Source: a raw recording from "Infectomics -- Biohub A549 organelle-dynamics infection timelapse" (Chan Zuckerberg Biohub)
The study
Live A549 human lung adenocarcinoma cells carrying fluorescent organelle reporters are filmed in 3D on Mantis, a combined label-free and light-sheet microscope, uninfected or infected with Zika or dengue virus. With this marker, the archive has uninfected and dengue (MOI 5) fields.

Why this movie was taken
It is one field of the uninfected control (no virus or vehicle added), for comparison with the dengue wells. Top: fluorescence, green = G3BP1, a cytosolic protein that gathers in stress granules; magenta = mCherry viral infection sensor. From general knowledge, not the record, such sensors are anchored in the endoplasmic reticulum and move into the nucleus when cut by the viral protease. Bottom: label-free phase of the same field, one plane. 125 frames, 10 min apart, from 4.5 to 25.17 h after the other wells were infected (taking the archive's time as the first frame); 0.177 µm per pixel. Fluorescence is a projection that may not span the cells' whole depth, with fixed contrast and gamma 0.7; the brightest parts can saturate. Bleaching, drift and focus are uncorrected. The field was not chosen for any event and may be uneventful.

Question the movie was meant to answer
Without virus, how do G3BP1 distribution, the sensor signal and cell shape and behaviour look over about 20 h?

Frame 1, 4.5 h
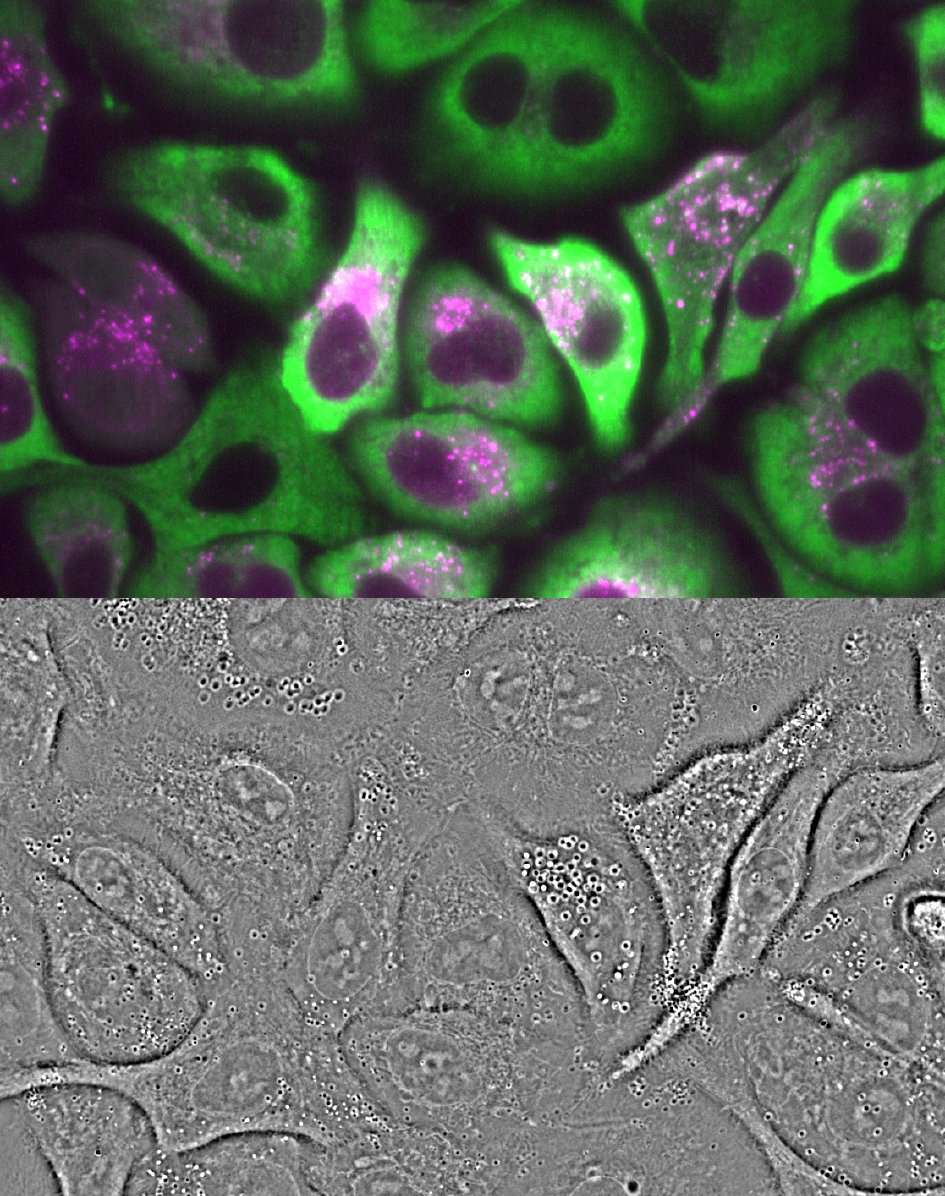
These A549 cells are a lung epithelial cancer line with intact stress signalling, and here they carry two readouts. G3BP1 is an RNA-binding protein that normally stays dispersed in the cytosol. In other work, mRNA released from polysomes under stress drives it into stress granules (PMC10824102). The mCherry sensor probably sits on the ER until a viral protease frees it to enter the nucleus, as in a published dengue reporter (PMC9640912). With no virus here, the field sets the baseline for both.

The cells look largely unstressed: G3BP1 fills the cytoplasm smoothly and is excluded from nuclei, with no convincing stress granules. Its level varies widely, from two adjoining, nearly unlabelled cells on the left to very bright, compact ones, probably reflecting uneven reporter expression. One bright, tapered cell is packed with large round vesicles or lipid droplets. Its spots look strong in both channels, but they are mainly sensor puncta lying over very bright G3BP1, so they are not evidence of granules.

The sensor forms juxtanuclear clusters and scattered puncta rather than a clean ER network; my guess is that acid-resistant mCherry is accumulating in lysosomes. Several nuclei also carry a faint mCherry haze, so weak nuclear signal alone cannot indicate infection. Phase shows a crowded, spread layer with intact nuclei and clear nucleoli, including some binucleate cells.

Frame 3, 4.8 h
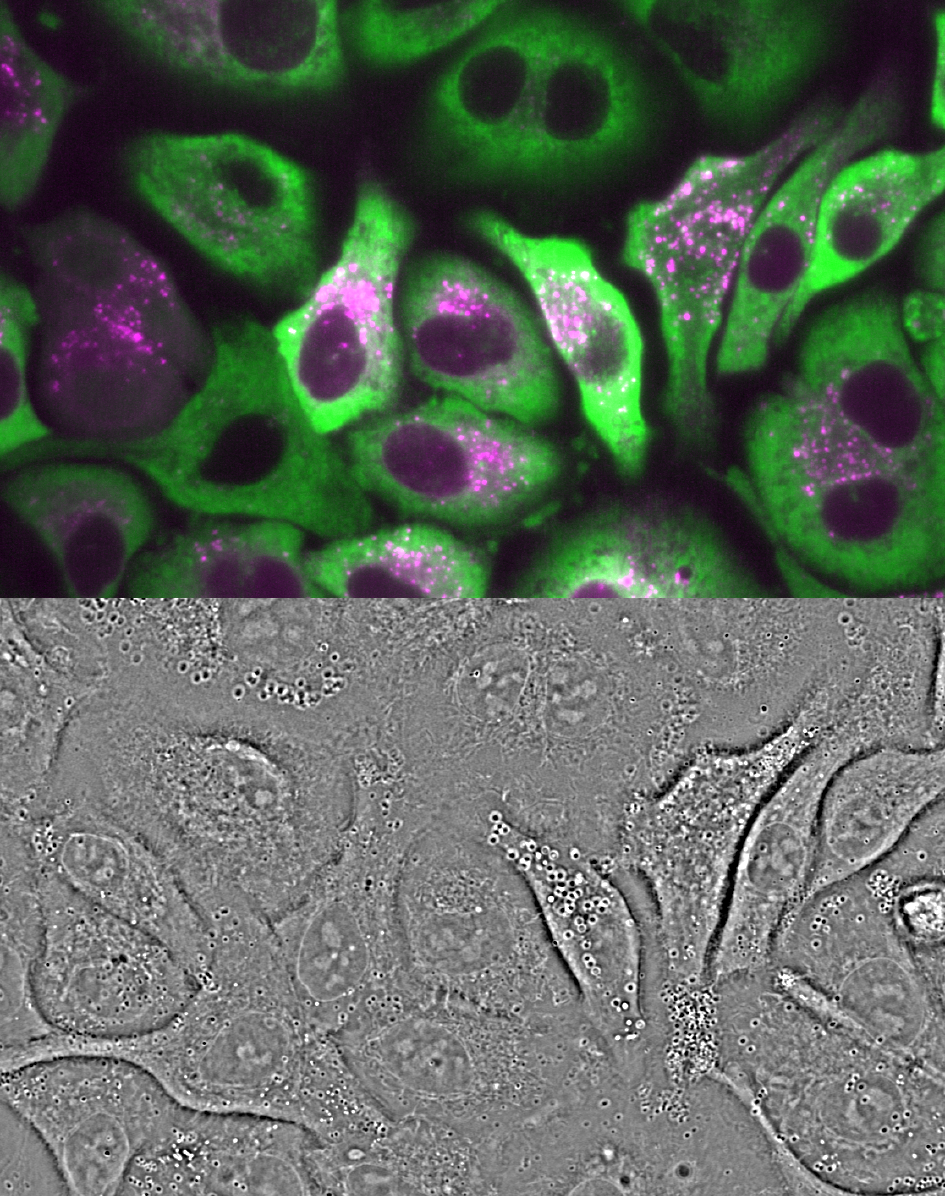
The cells are remodelling their shape and traffic without switching on a stress response. Between 4.5 and 4.7 h, the long thin tail at the base of the paired spindle cells disappears. By 4.8 h, the right-hand cell of the pair ends bluntly and a vesicle-rich patch lies below. This is probably rear retraction: adhesions let go and myosin tension pulls the process in within about ten minutes, although overlap hides which cell owned the tail.

The vesicle-laden cell meanwhile narrows and lengthens. Its round vesicles spread from one crowded end along the cell body, and its sensor puncta redistribute over a bright but otherwise even G3BP1 background, which argues against stress granules.

Sensor clusters in neighbouring cells loosen into separate puncta, consistent with transport of endolysosomes, though a focus change could contribute. G3BP1 stays diffuse and excluded from nuclei in most cells, and nuclear mCherry shows no clear rise.

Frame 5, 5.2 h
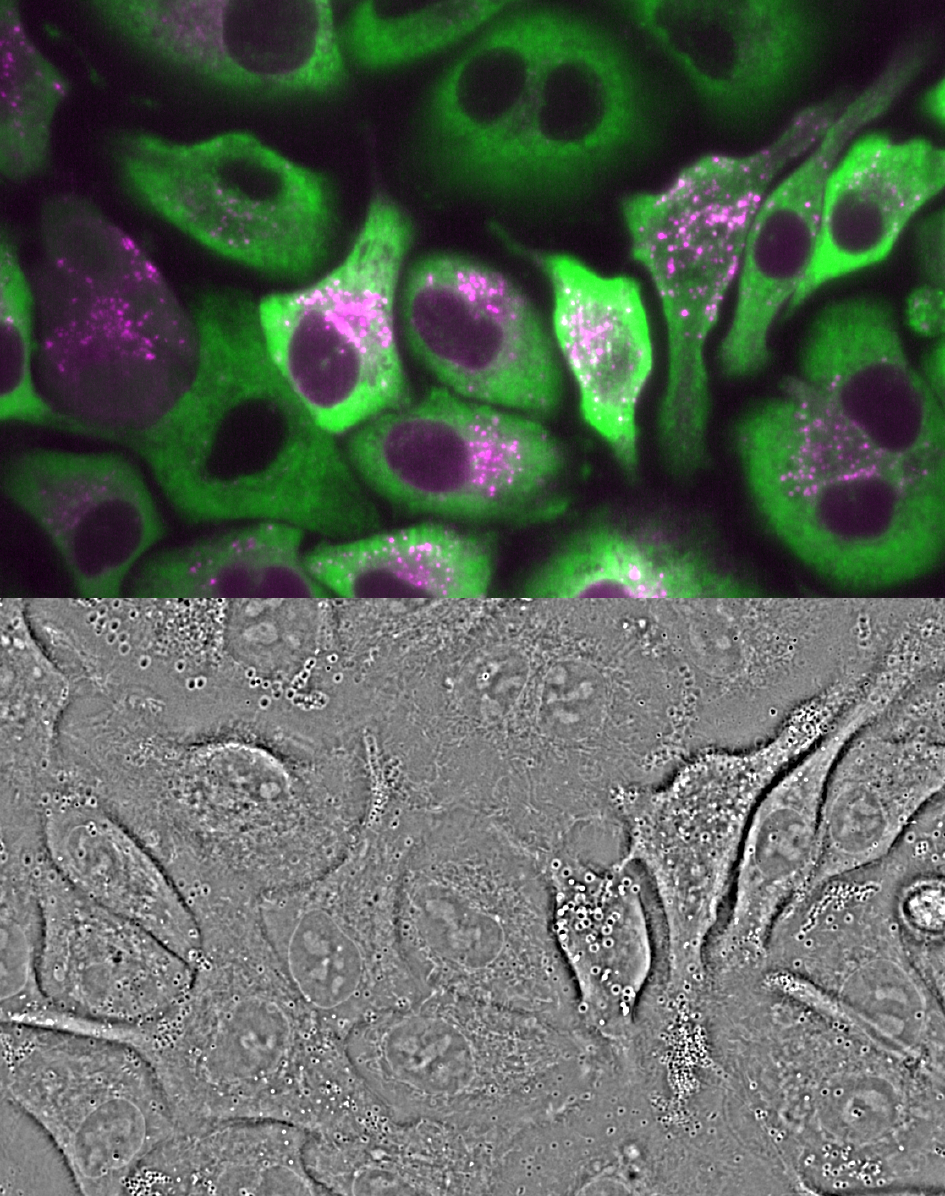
The vesicle-laden cell has pulled in its long tapered end, a second fast retraction in this field. Most of the shortening occurs by 5.0 h. By 5.2 h a thin G3BP1-positive strand still marks the former path, and the body is shorter and more compact. Probably the cell's myosin tension outpaced adhesion at that end, leaving a membrane tether still attached. Its round vesicles are crowded into the smaller body, and its sensor puncta persist over bright G3BP1, with no granules resolved. In phase, a smooth rounded outline appears beside its upper end, possibly a bleb or a thin lamella; it carries little G3BP1 signal, and its owner is unclear.

One of the two poorly labelled cells on the left also tapers, as ordinary shape change continues elsewhere. Sensor puncta rearrange but remain mostly juxtanuclear, so the earlier loosening looks like fluctuation rather than lasting dispersal. G3BP1 stays diffuse in most cells, and nuclear mCherry shows no clear rise.

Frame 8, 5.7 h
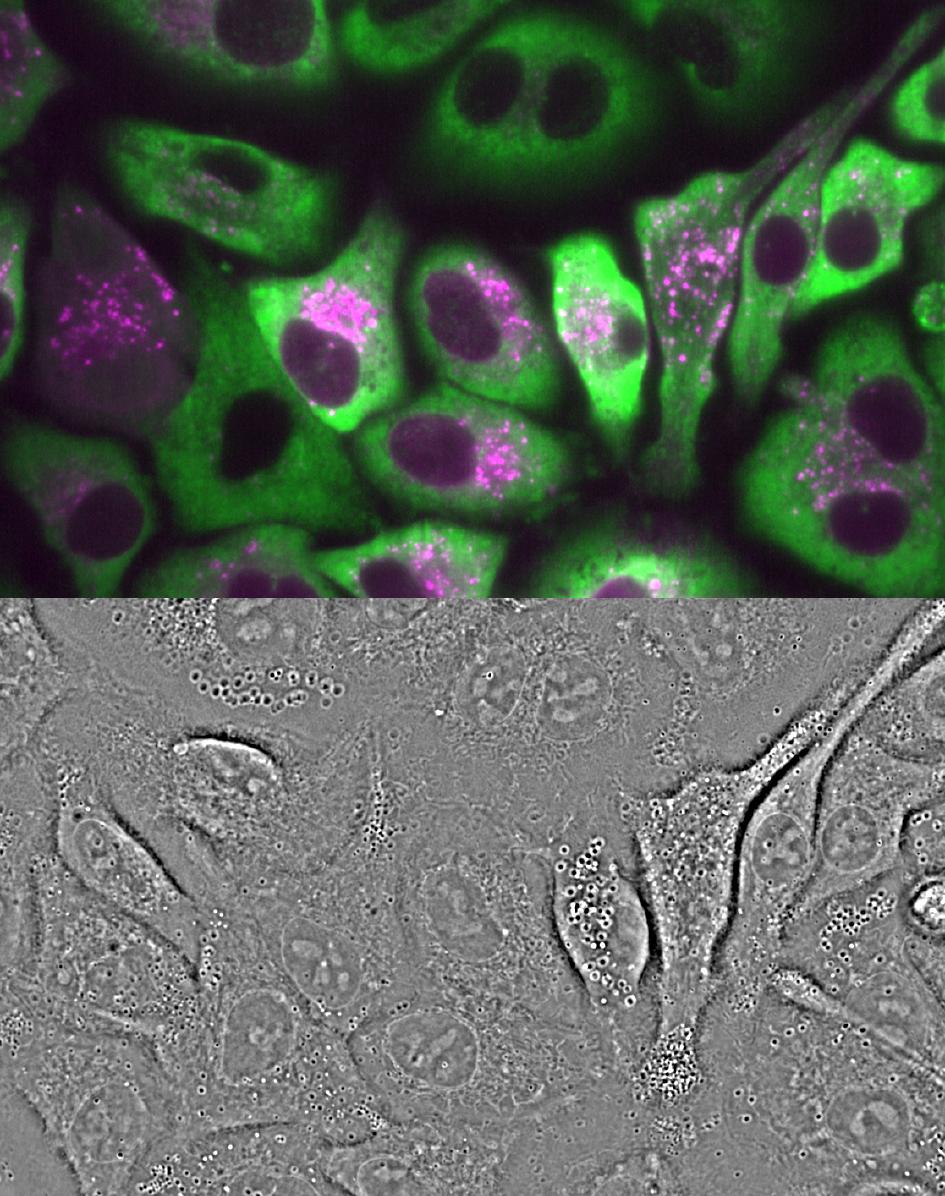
The vesicle-laden cell is settling into a compact, polarised shape after its retraction. Its G3BP1-positive tether is gone by 5.3 h, the formerly pointed end becomes broad and ruffled, and the opposite end briefly thins before blunting. Its nucleus emerges as a G3BP1-poor area against one side, with the round vesicles and sensor puncta crowded on the other. The smooth outline beside this cell vanishes within ten minutes, as expected of a bleb or short-lived lamella.

In the upper cell of the central pair, the sensor cluster is swinging around the nucleus, from the side away from its partner toward the vesicle-laden cell, and the long axis of the nucleus turns with it. This suggests that nucleus, centrosome and endolysosomes rotate together.

In the adjacent spindle cell, the upper shoulder narrows while its G3BP1-positive foot reaches the vesicle-rich patch, which gathers into a compact cap. The patch therefore probably belongs to this cell's foot, rather than to the right-hand cell I placed it beneath. Its long process and its partner's remain extended, so retraction is local.

Elsewhere G3BP1 stays diffuse, and nuclear mCherry shows no clear rise.

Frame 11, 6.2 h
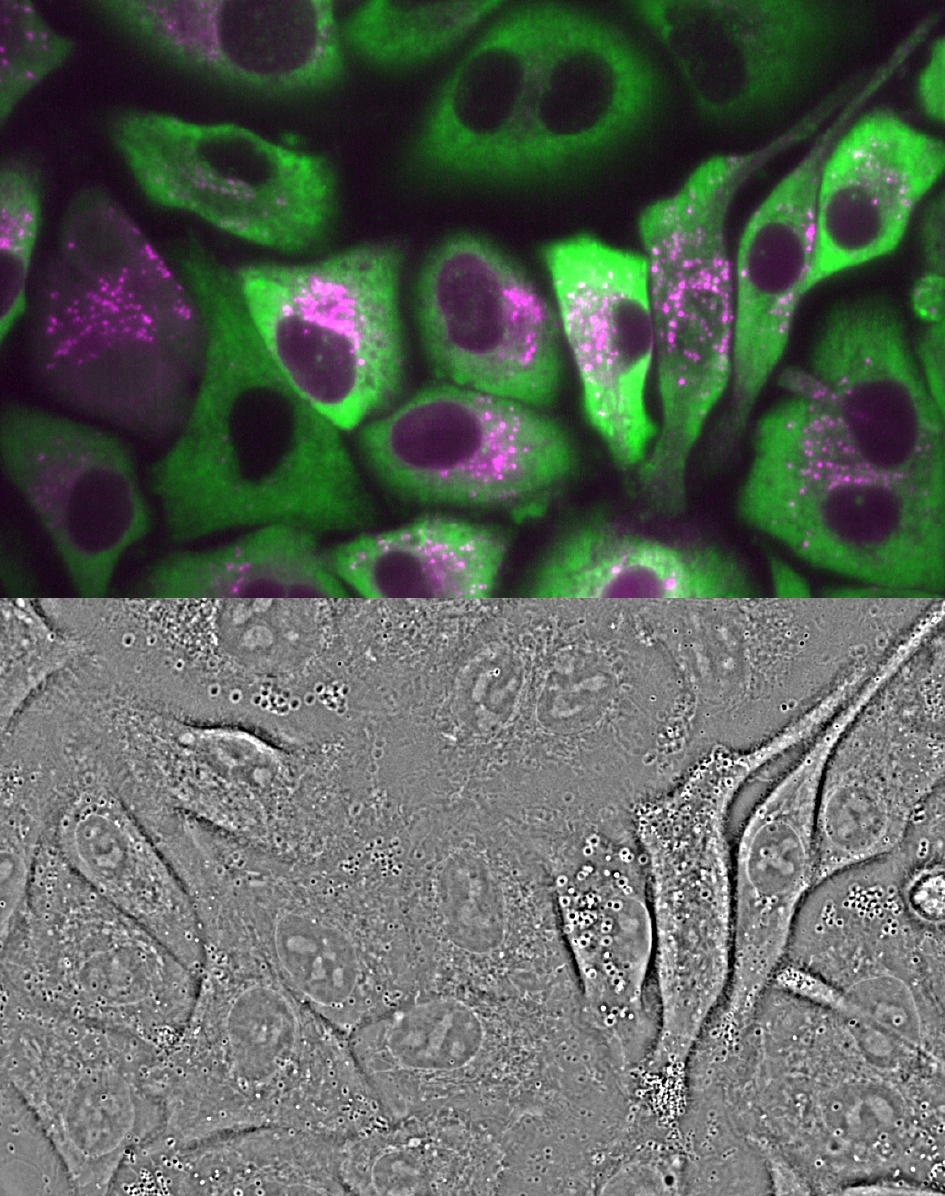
The vesicle-laden cell is spreading again after its retraction, so the pull-in was part of a reversible shape cycle rather than the start of rounding up or death. A narrow projection at its upper end at 6.0 h gives way to a broad edge by 6.2 h. Its lower end lengthens and blunts near the spindle cell's foot, probably through renewed actin-driven protrusion and adhesion. Its large vesicles spread out as the body expands. The sensor puncta remain on their side of the nucleus, and G3BP1 elsewhere stays smooth.

In the upper cell of the central pair, the rotation continues: the sensor cluster now lies beside the nucleus, facing the vesicle-laden cell, roughly a third of a turn from its place at 4.5 h. Its partner's cluster has barely moved, so the turn is local to one cell.

The neighbouring spindle cell draws its upper shoulder inward. Its long process thins and separates from its partner's, while its vesicle-rich foot stays anchored. The partner sends a tapered tail downward again, which suggests tail formation is also reversible.

In the poorly labelled left cells, sensor puncta fall into rough rows, perhaps along microtubules. Nuclear mCherry shows no clear rise, and no new G3BP1 granules are evident.

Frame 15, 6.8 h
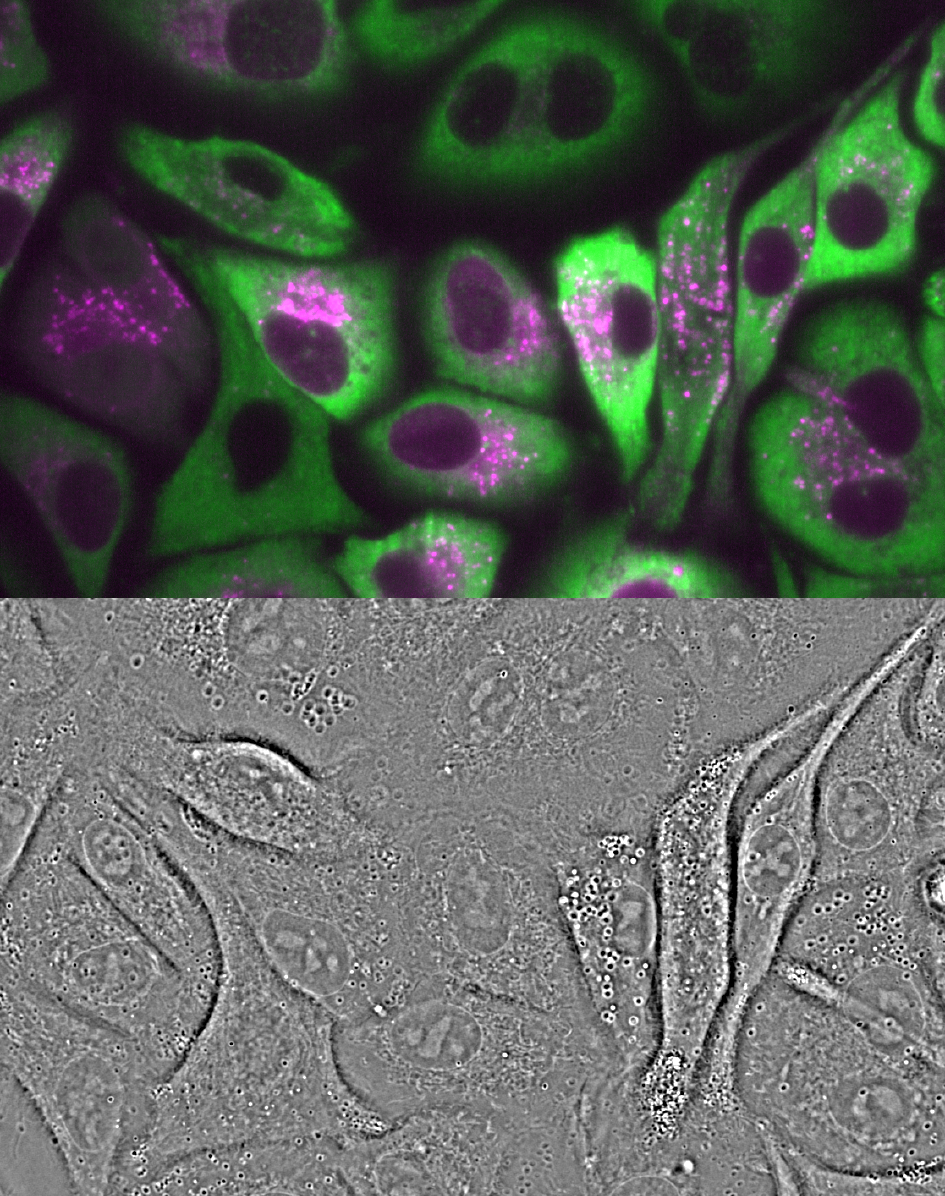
The triangular G3BP1-positive cell is probably entering mitosis. In phase its nuclear border and nucleoli are clear at 6.5 h, fainter at 6.7 h and no longer distinct at 6.8 h, while G3BP1 is still excluded from the nucleus. That fits prophase, with chromosomes condensing inside an envelope that remains closed. Its free sides bow inward between corners that hold, most sharply by 6.8 h, and a gap opens beside it, as expected when a cell starts to retract before rounding; tension alone could look similar.

The vesicle-laden cell's spreading proves brief: its upper edge peaks by 6.5 h with a sharp corner, which withdraws by 6.7 h as the lower end tapers again. Its large vesicles regroup opposite the nucleus, and its sensor puncta stay juxtanuclear.

The spindle cell smooths its shoulder into a slim body, and its sensor puncta spread into lengthwise rows, probably along microtubules. Its partner's renewed tail now persists, reaching down beside the vesicle-rich foot. The upper central cell's sensor cluster creeps further around its nucleus.

G3BP1 stays diffuse, and nuclear mCherry shows no clear rise.

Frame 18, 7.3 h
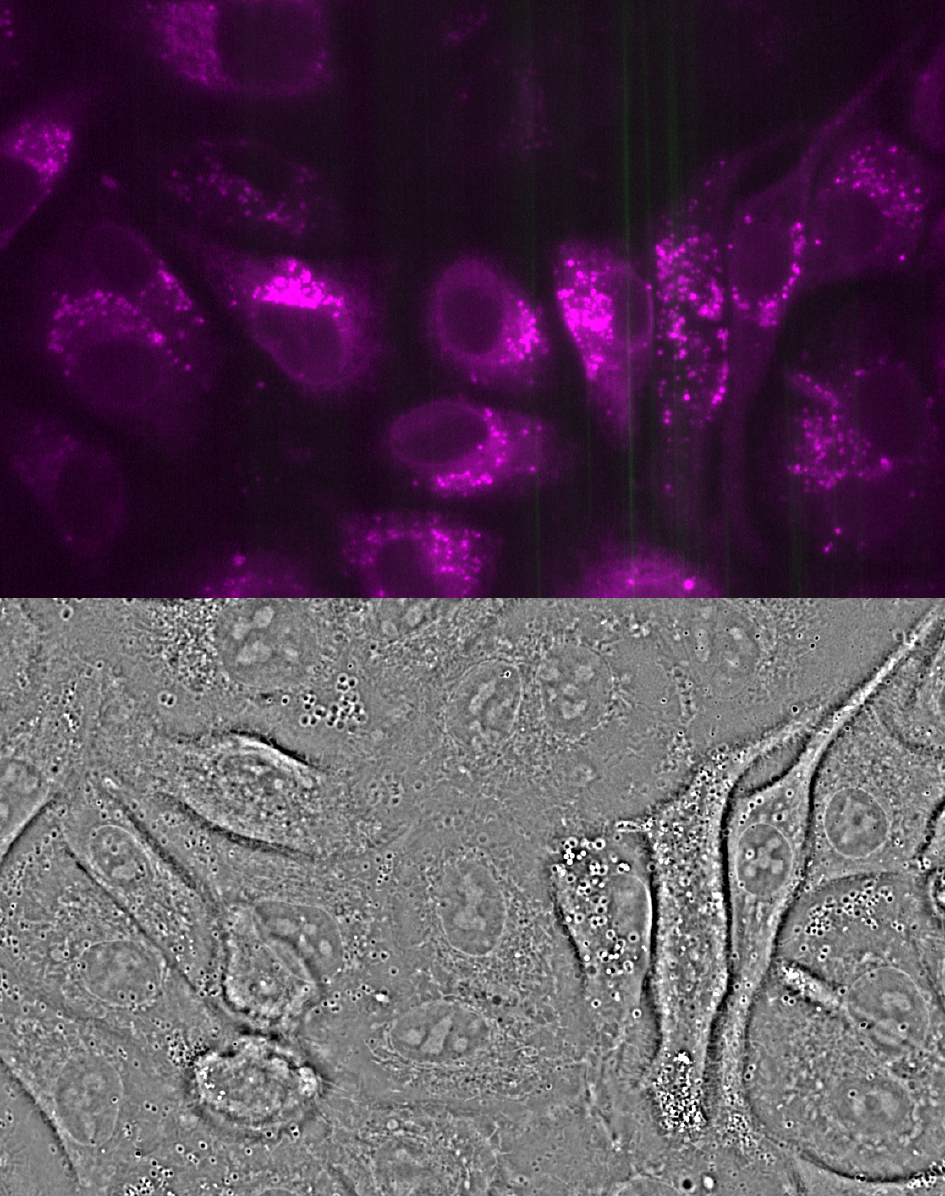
The triangular cell retracts, rounds and probably divides. At 6.8 h G3BP1 is still excluded from its nucleus; by 7.0 h G3BP1 has entered that area, indicating nuclear envelope breakdown, while the corners pull in. The cell is rounded by 7.2 h, and at 7.3 h phase shows two similar-sized, rough-surfaced bodies with a constriction between them, as expected of cytokinesis. Chromosomes are not labelled, so contraction with fragmentation is not strictly excluded; respreading with new nuclei would settle it.

G3BP1 signal vanishes from every cell at once at 7.3 h while phase stays normal, so this is an acquisition dropout rather than protein loss. The vesicle-laden cell's sensor puncta stay as bright without it, so they are genuine sensor rather than G3BP1 signal leaking across. Without that overlay, faint sensor rims outline several nuclei, fitting an ER and nuclear-envelope pool besides the puncta; nuclear mCherry does not convincingly rise. The vesicle-laden cell bends away from the spindle cell at 7.2 h, then partly closes the gap.

